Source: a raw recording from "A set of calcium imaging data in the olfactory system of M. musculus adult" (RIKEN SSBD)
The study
Two-photon GCaMP imaging in living adult mice at several levels of the olfactory system, comparing activity during nasal airflow (natural breathing, artificial sniffing or continuous flow) with activity during odors at several dilutions.

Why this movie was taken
It is one recording of many, here with an increase in nasal airflow (rates unknown) under artificial sniffing, one cycle per 0.6 s (inferred). The same series includes an amyl acetate 1:2000 trial. The field is olfactory bulb glomeruli; the signal is inferred to come from mitral/tufted cell dendrites. GCaMP variant and genotype are not given. Both panels show the same 489 x 24 µm strip. Top: gray fluorescence. Bottom: dF/F against the mean of 36-41 s, blurred 4 µm: black no change, red +30%, yellow +80%, white +150% or more, blue -25%, cyan -50%. Frames are 0.110 s apart, each the mean of 3 scans, covering 36.0-63.8 s of a 70 s recording. Stimulus times are not recorded; onset near 43 s is inferred from other trials, and the end is unknown. There is no breathing trace and no motion or bleaching correction, so tissue shifts can mimic dF/F changes.

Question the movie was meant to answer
Does calcium in the glomeruli change when nasal airflow is increased, and if so where, when and in which direction?

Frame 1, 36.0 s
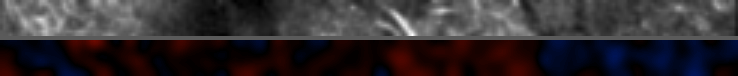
This strip crosses several olfactory bulb glomeruli, the neuropil balls where axons of olfactory sensory neurons sharing one receptor type meet the apical dendrites of mitral and tufted cells. GCaMP, inferred to be in those dendrites, brightens as calcium enters during spikes and synaptic depolarization. Periglomerular and short-axon cells, not identifiable here, normally inhibit both the sensory terminals and the dendrites. From other work, many sensory neurons respond to the mechanical force of air as well as to odorants, so each sniff can drive glomeruli even in clean air. Raising the flow could therefore excite some glomeruli, while others fall through lateral inhibition or adaptation.

The bulb is now in its baseline state, presumably under the lower airflow with artificial sniffing. Mottled dendritic neuropil fills one end, the middle and the dimmer opposite end; a dark gap, probably a vessel or a space between glomeruli, separates the first two, and a bright thin process, probably a dendrite, crosses the middle. Calcium lies close to its reference mean: the middle neuropil is slightly above it and the dimmer end slightly below. That regional split could be sniff-locked or spontaneous activity, but a small tissue shift could also produce it, and one frame cannot tell.

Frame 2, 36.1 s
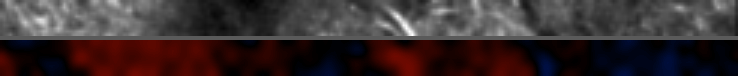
The bulb is still at baseline, well before the inferred increase in airflow. GCaMP signal in the neuropil bordering the dark gap, and in part of the gap itself, went from close to its mean to roughly 10% above it within 0.11 s. The middle neuropil stayed slightly above its mean, and the dimmer end remained slightly below, though less uniformly.

Sniff-driven input could produce a rise this fast: sensory axons release glutamate, and calcium then enters the mitral and tufted dendrites through NMDA receptors and voltage-gated channels. If so, the rise should return about every 0.6 s with the artificial sniff. But it is small, spills beyond the neuropil into the gap, where little baseline fluorescence makes dF/F sensitive to slight tissue movement or noise, and rests on a single frame. I would not yet call it a glomerular response; for now it indicates how much the baseline can fluctuate without the stimulus.

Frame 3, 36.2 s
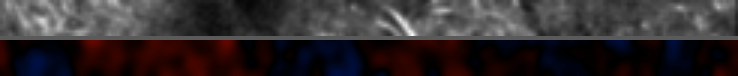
The bulb is still at baseline, and the small rise of the previous frame is already fading. The neuropil between the bright end and the dark gap has dropped most, from about 10% to 4% above its mean, and remains slightly raised. The middle neuropil, including the area around the bright process, has slipped from about 6% to 2%, and the dimmer end sits at its mean with only scattered low spots.

If these are sniff-driven calcium transients, sensory input is waning as mitral/tufted dendrites extrude calcium. In other work GCaMP6f decays in roughly 150 ms (PMC7378796), so a loss of half or more of a small signal in 0.11 s is possible for a fast variant, but the variant here is unknown; shot noise and slight tissue movement remain possible too. The process has not shifted sideways, which argues against a large lateral displacement but not a small change in depth. Less than half of a 0.6 s sniff cycle has been seen, so rhythm cannot yet be tested.

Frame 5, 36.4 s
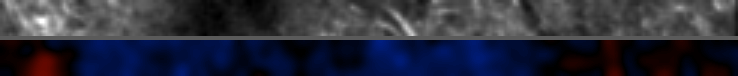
The bulb is still at baseline, yet the middle neuropil and the neuropil bordering the dark gap have swung from slightly above their mean to about 7% below it, locally 10%, in two nearly equal steps of 0.11 s. The dimmer end has meanwhile drifted to its mean, evening out the regional pattern seen at the start. A fall this broad and sustained makes shot noise, which I considered last time, an unlikely main cause.

It could be the trough of a sniff cycle, with sensory glutamate release waning and mitral/tufted dendrites clearing calcium, perhaps with periglomerular inhibition helping. But the fall includes the dark gap, so a slight depth shift with breathing or pulse could contribute. Inside a band of bright processes at the bright end, one patch rose to about 10-13% as its surroundings fell, which fits either local dendritic activity or a structure moving into focus. A return of the high phase about 0.6 s after the earlier one would suggest sniff locking, but movement tied to breathing could repeat too.

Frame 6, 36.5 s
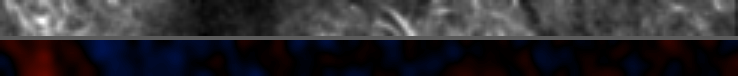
The bulb is still at baseline, and the broad dip is ending. The middle neuropil has climbed from about 7% below its mean to about its mean within 0.11 s, while the neuropil between the bright end and the dark gap is recovering but still partly low. The dimmer end stays mixed around its mean.

A new sniff could be starting to refill mitral/tufted dendrites with calcium, since GCaMP can rise this quickly. The dark gap recovered with the neuropil, so tissue returning to its earlier depth is also possible, although a shared sensory rhythm, with light from neighbouring neuropil spilling into the gap, would look the same.

The raised processes at the bright end have stayed up, at about 7% and locally 10%, and the rise has spread slightly while their surroundings recovered. Their different time course weakens the idea that they only mirror the dip, but both local dendritic activity and a residual focus shift remain possible. The cycle is not complete, so sniff locking is still untested.

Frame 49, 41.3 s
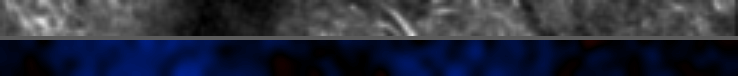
The glomeruli have kept a small, regular baseline rhythm for almost 5 s, and one group of processes has shown a large transient of its own. The present dip, about 5-8% below the mean in the middle and bright-end neuropil, is the low phase; the same tissue stood about 5% above it near 40.9 s. The cycle lasts 0.60 s, matching the inferred artificial sniff, and averages about 13 points from trough to peak, so sniffs probably drive sensory glutamate release and mitral/tufted calcium entry. The bright end runs slightly after the middle; the dimmer end moves weakly, by about 3 points, and nearly opposite.

Near 40.0 s the branched bright processes at the bright end jumped to about 35% above their mean in roughly 0.2 s and faded over about 0.6 s. The neuropil beside them and the texture elsewhere hardly changed. This fits a burst of calcium in one cell's dendrites or a small bundle, seemingly spontaneous, better than movement of the tissue.

The gap follows the bright end, probably through its out-of-focus light. Any flow effect must now exceed this rhythm or shift its mean.

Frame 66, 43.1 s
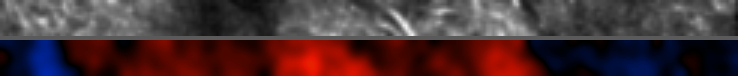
The middle neuropil is probably beginning its response to increased airflow: GCaMP signal now exceeds the earlier sniff rhythm, at the inferred onset near 43 s. The preceding cycle was ordinary, with a modest rise at 42.7 s and a dip by 42.9 s. Neuropil beside the dark gap then rose at 43.0 s while its surroundings were still low, reaching about 20% above its mean, and over 30% at its brightest, within the next 0.11 s. A second focus, at the edge facing the dimmer end, followed to just under 20%.

Stronger airflow probably drives more synchronous sensory glutamate release, admitting more calcium into mitral/tufted dendrites. Two separate starting points suggest two glomeruli within what I have called the middle. The sharp stop before the dimmer end, with the bright process still in place, fits glomerulus-specific drive better than a whole-field shift. The rise also comes slightly earlier than the previous cycle predicts, but one peak cannot establish a sustained response.

The branched processes that flared at 40.0 s, and more weakly near 41.8 s, have been falling since and are now about 10% below their mean. Their fall began before this rise; the end of a burst, early inhibition or a slow focus change could explain it.

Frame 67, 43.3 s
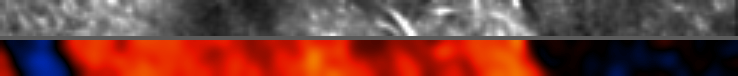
The increased-airflow response, if that is what this is, has now recruited neuropil on both sides of the dark gap. In about 0.11 s, GCaMP signal in the two middle foci climbed to about 35-40% above its mean, locally over 50%, far beyond the roughly 7% peaks of the baseline rhythm. Most of the bright-end neuropil jumped from under 10% to about 33%, slightly behind the first focus. Sensory axons are probably releasing glutamate onto several glomeruli almost together, with dendritic spiking spreading calcium through each mitral/tufted tuft. The gap's parallel rise is probably out-of-focus light from the bright-end glomerulus, whose timing it shares.

The dimmer end stays near or slightly below its mean, behind the same sharp border. With the bright process in place, this strengthens the case for glomerulus-specific drive over movement, though depth shifts are not excluded.

The branched processes at the bright end stay about 10-15% below their mean while tissue on both sides rises. The low band is only some 20-25 µm wide, too narrow for a whole suppressed glomerulus, but it has the outline of the structure that flared at 40.0 s. Local inhibition of those processes is therefore possible; a small depth change is the alternative.

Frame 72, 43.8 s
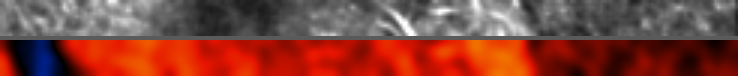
The airflow response is becoming sustained across several glomeruli, with the sniff rhythm riding on a raised calcium level. The middle neuropil stayed high until 43.4 s, sagged to roughly 20-30% above its mean by 43.6-43.7 s, and is climbing again at the focus facing the dimmer end. That trough stays well above the earlier ones at about -7%. Stronger sniffs are probably delivering sensory glutamate faster than mitral/tufted dendrites clear calcium, and slow GCaMP decay adds to the summation.

The bright-end neuropil peaked slightly later, near 50% at 43.4-43.5 s. The dimmer end rose later still, to about 15-20% at 43.6-43.7 s, and is falling as the middle rises. I earlier took the sharp border to separate responding from unresponsive tissue; it now looks more like a difference in phase and strength.

This opposite timing, with the process in place, argues against uniform movement, though tilting tissue could mimic it. The branched processes at the bright end remain below their mean, by about 7-10%, while both sides brighten.

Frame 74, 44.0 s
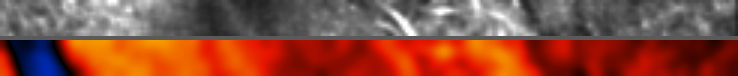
The second strong sniff cycle is travelling through the glomeruli in much the same order as the first. The focus facing the dimmer end peaked just above 50% at 43.9 s; bright-end neuropil is now also near 50%, locally 60%, roughly 0.6 s after its first peak and slightly above it. The dimmer end dipped at 43.9 s and is now rising to about 15-25%. Neuropil on the middle side of the dark gap is the exception: it led the first cycle but barely rose in this one and is sagging through about 20%, so its glomerulus responds to the onset more than to each sniff.

The repeated order elsewhere suggests that each glomerulus keeps its own sniff phase, probably set by when its sensory neurons fire and how strongly local inhibition shapes the mitral/tufted response. Stronger airflow would raise the amplitude without erasing that timing. Sideways displacement stays within a few tenths of a micrometre, so it does not easily produce the sequence.

The low processes at the bright end stay about 10% below their mean, almost without fluctuation although both neighbours swing. In other work inhaled clean air can suppress mitral and tufted cells (PMC6597857), so steady inhibition is plausible, as is a slow focus change.

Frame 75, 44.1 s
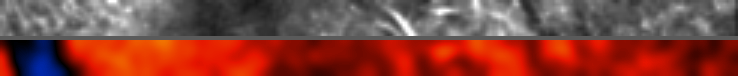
The second strong sniff cycle is now passing to the dimmer end while the glomeruli that led it decline. Bright-end neuropil has dropped from about 50% to 40% above its mean, and the focus facing the dimmer end from about 45% to just over 30%. The dimmer end is still climbing: a patch just past the border went from roughly 25% to 35-40% within 0.11 s, with weaker, patchy rises beyond it.

The dimmer end last peaked at 43.6-43.7 s, so this late rise repeats the earlier order at about the sniff interval and is somewhat larger. Its sensory axons probably fire later in each sniff, or feedforward periglomerular inhibition delays its mitral/tufted dendrites; calcium left from the previous sniff could add to the peak. The patch's fine texture largely stays in place while brightening, which favours calcium, though a small depth change remains possible.

The low processes at the bright end stay about 10% below their mean, untouched by the falling phase around them.

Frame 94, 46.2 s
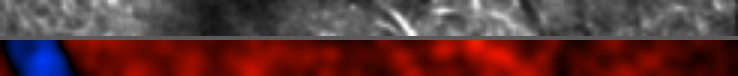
The glomeruli have lost much of their early airflow response about three sniffs later, but calcium still rides above baseline. In the last complete cycle, bright-end neuropil peaked near 23% above its mean, against about 50% before, and the focus facing the dimmer end near 30%, also against about 50%. Troughs have fallen to roughly 5-10%, still above the -7% of baseline. Each sniff still moves these regions by about 17-20 points, more than the 13 at baseline, so what remains is both a raised mean and a somewhat stronger sniff response.

Continued strong airflow could produce this decline if sensory neurons adapt, their terminals are presynaptically inhibited or depleted of transmitter, or local inhibition limits mitral/tufted dendrites. With long odor exposure, the comparable decline was mainly peripheral (PMC4585128). The larger swing makes it less likely that the flow has already returned to its old level, though its end time is unknown.

The timing survives: the dimmer end still peaks last, at about 15-20% near 46.0 s, as the middle falls. The bright-end processes have stayed below their mean since about 42.7 s, now by 15% and locally over 20%, far longer than any dip at baseline. Inhibition scaling with the neighbours' activity would have eased by now, so inhibition from elsewhere, less input or a focus change fits better.

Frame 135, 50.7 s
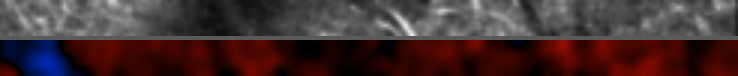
The glomeruli have settled onto a plateau, keeping a small calcium excess about 7.5 s after the inferred flow increase. Over the latest cycle, the middle neuropil fell to about its mean, then peaked near 16-20%; bright-end neuropil peaked just later, near 16%. Troughs lie about 7 points above the baseline ones, and each sniff still moves these regions by about 16-18 points against 13 before. Calcium fell quickly until about 47 s and only slowly since, so partial sensory adaptation or presynaptic inhibition under continuing flow is more likely than an early end to it.

Sniff timing persists: the dimmer end is high when the middle is low, and by 50.7 s it is rising again, to about 10%, as the middle falls. Slow drift could contribute to the remaining offset.

The bright-end processes have regained activity. From about 47.8 s they fluctuated again, rising to some 8% above their mean near 49.9 s, before sinking to about 10% below it now. They tend to brighten when their neighbours are lowest; weak reciprocal inhibition or sniff-linked movement could cause that.

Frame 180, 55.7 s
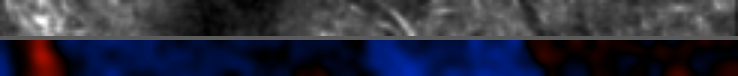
The glomeruli have lost the last of their airflow response, and they lost it quickly. Until about 55 s the middle and bright-end neuropil held a mean excess of roughly 4-7%, with sniff peaks of about 12-15%. The cycle peaking near 55.3 s reached only 6-8%, and the present trough, about 10% below the mean, is already slightly deeper than the original ones. The dimmer end, nearly 8% high at 55.0 s, is back at its mean.

After a plateau of several seconds, a loss within about two sniffs fits an end of the stronger flow better than continuing adaptation: sensory glutamate release would drop at once and mitral/tufted dendrites would clear the remaining calcium. In the odor trial on this strip, the dimmer end's excess is lost over the same second, consistent with a shared stimulus end. Bleaching would be gradual. The dimmer end still stays higher when the middle falls, so its sniff phase survives, weakly.

The bright-end processes flared again near 53.3 s, to about 17%, and are now 11-17% above their mean while the tissue around them falls. They behave as a separate unit, plausibly freed from inhibition, although slight displacement may add to the low strip along the bright process.

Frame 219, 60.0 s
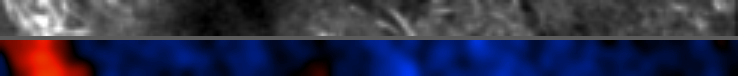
The glomeruli have moved below their original baseline into a lower, flatter state. From the first undershooting trough near 55.7 s, the cycle mean kept falling for about another second, to roughly -12% in the middle and bright-end neuropil and -7% in the dimmer end, and was lowest at 57-58.5 s. The bright end has since recovered partly, to about -5%; the middle has regained only 1-2 points and the dimmer end almost nothing.

The latest cycle in the middle runs from about -6% to -13%. Sniffs now move it by about 7 points, against 12 at baseline, so weaker or less synchronous sensory input probably follows the stronger flow, through adapted sensory neurons or lingering presynaptic inhibition. The onset is too abrupt for bleaching. Fine texture in the middle has shifted by a few tenths of a micrometre and matches the baseline less well, so a focus change probably contributes too.

The bright-end processes have flared repeatedly, near 59.2 s to about 29% and near 59.9 s to about 32%, with the same branched outline as the flare at 40.0 s. That favours renewed dendritic bursting in one structure, strongest when its neighbours are lowest; sniff-linked movement is now measurable and may enlarge it.

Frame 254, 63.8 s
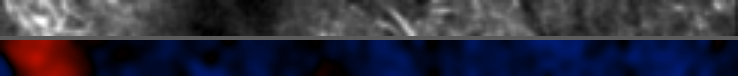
The glomeruli still follow the sniff cycle about a lowered mean, and their swing has partly recovered. GCaMP signal in the middle neuropil fell to about -14% at 63.5 s, then rose within two frames to about -3% at 63.7 s. Swings of about 10 points since 61.5 s, against 7 earlier and 12 at baseline, suggest that the flattening I linked to adaptation or presynaptic inhibition is slowly lifting. The mean has hardly followed, so slow bleaching or drift probably adds to it, though reduced sensory drive remains possible. The dimmer end, nearly flat around -8%, is again lowest as the middle peaks.

The bright-end processes have burst once more, to nearly 50% at 63.5 s in the middle's trough, falling to about 18% by 63.8 s. The outline matches the spontaneous flare at 40.0 s, so calcium in one dendritic structure is the likelier cause, with some movement added.

Overall, the recording supports a broad, phase-staggered calcium increase from about 43 s, waning over several seconds and ending near 55.5 s in an undershoot. No whole glomerulus was clearly suppressed during the increase, but these processes stayed low and quiet through its strongest seconds, a candidate for suppression that one trial cannot confirm.

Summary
Sensory axons in each glomerulus pass sniff-driven input to mitral/tufted dendrites, while local interneurons normally limit it. From 36 to 43 s, GCaMP signal in the middle and bright-end neuropil cycled every 0.60 s between roughly -7% and +7%, matching the inferred artificial sniff; the dimmer end ran weakly and nearly opposite. From 43.0 s, calcium rose beside the dark gap, at the focus facing the dimmer end, then in the bright-end neuropil, with means near 50% (locally 60-65%) at the focus and bright end by 44 s. The dimmer end followed about 0.2 s later and reached about 20%. Stronger airflow probably increased sensory glutamate release.

By 46.2 s the response had roughly halved, then declined slowly to a small excess that lasted to about 55 s, with each sniff still moving calcium more than at baseline. Between about 55.2 and 57 s all regions lost it and fell below their means, by about 12% in the responding neuropil, then recovered only partly. The flow probably ended near 55.5 s: in the odor trial on the same strip, the dimmer end also loses its response over that second.

A branched bundle of processes at the bright end behaved separately. It flared near 40.0 s, stayed low and quiet from about 42.7 to 46.4 s, and flared repeatedly after 56 s.

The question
Partly. Calcium did change at the inferred flow increase: it rose from 43.0 s across the middle and bright-end neuropil, and later and less in the dimmer end. The 43.3-44.1 s frames show this best; 46.2 and 50.7 s show the decline, and 55.7 and 60.0 s the undershoot. The response differs from the odor trial, where the bright end did not rise, so it is not one fixed whole-field shift. No whole glomerulus was clearly suppressed. The bright-end processes (43.8, 46.2 s) are a candidate decrease, at about -10 to -15%, but their fall began slightly before the rise and they vary at rest. Unrecorded stimulus times, uncorrected motion and a single airflow trial prevent firm attribution.

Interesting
1. A fast loss near 55.5 s and an undershoot with flattened sniff responses, about 12 s after onset. In the odor trial, the glomeruli that had responded also undershot, more than the unresponsive bright end, which favours adapted sensory neurons or lingering presynaptic inhibition over bleaching. Moderate confidence in the event, low in its cause, since texture also shifted. Test: log flow, vary its duration, image a static red marker for focus, and block GABA-B receptors.

2. Glomerular regions kept a staggered sniff phase: the focus first, bright end about 0.05 s later, dimmer end nearly half a cycle later. Neuropil beside the gap led the onset but followed sniffs weakly. This could reflect receptor-specific latency or feedforward inhibition. Moderate confidence. Test: record the sniff waveform, vary its period, and image sensory axons and mitral/tufted dendrites separately.

3. The bright-end processes flared as one branched unit at baseline, in the odor trial before the response, and after the flow, but not during its strongest seconds. They may be dendrites of a spontaneously bursting cell inhibited by neighbouring glomeruli. High confidence that one structure recurs, low in suppression, since depth movement could add. Test: repeat flow trials, image it in depth, and block GABA-A receptors.

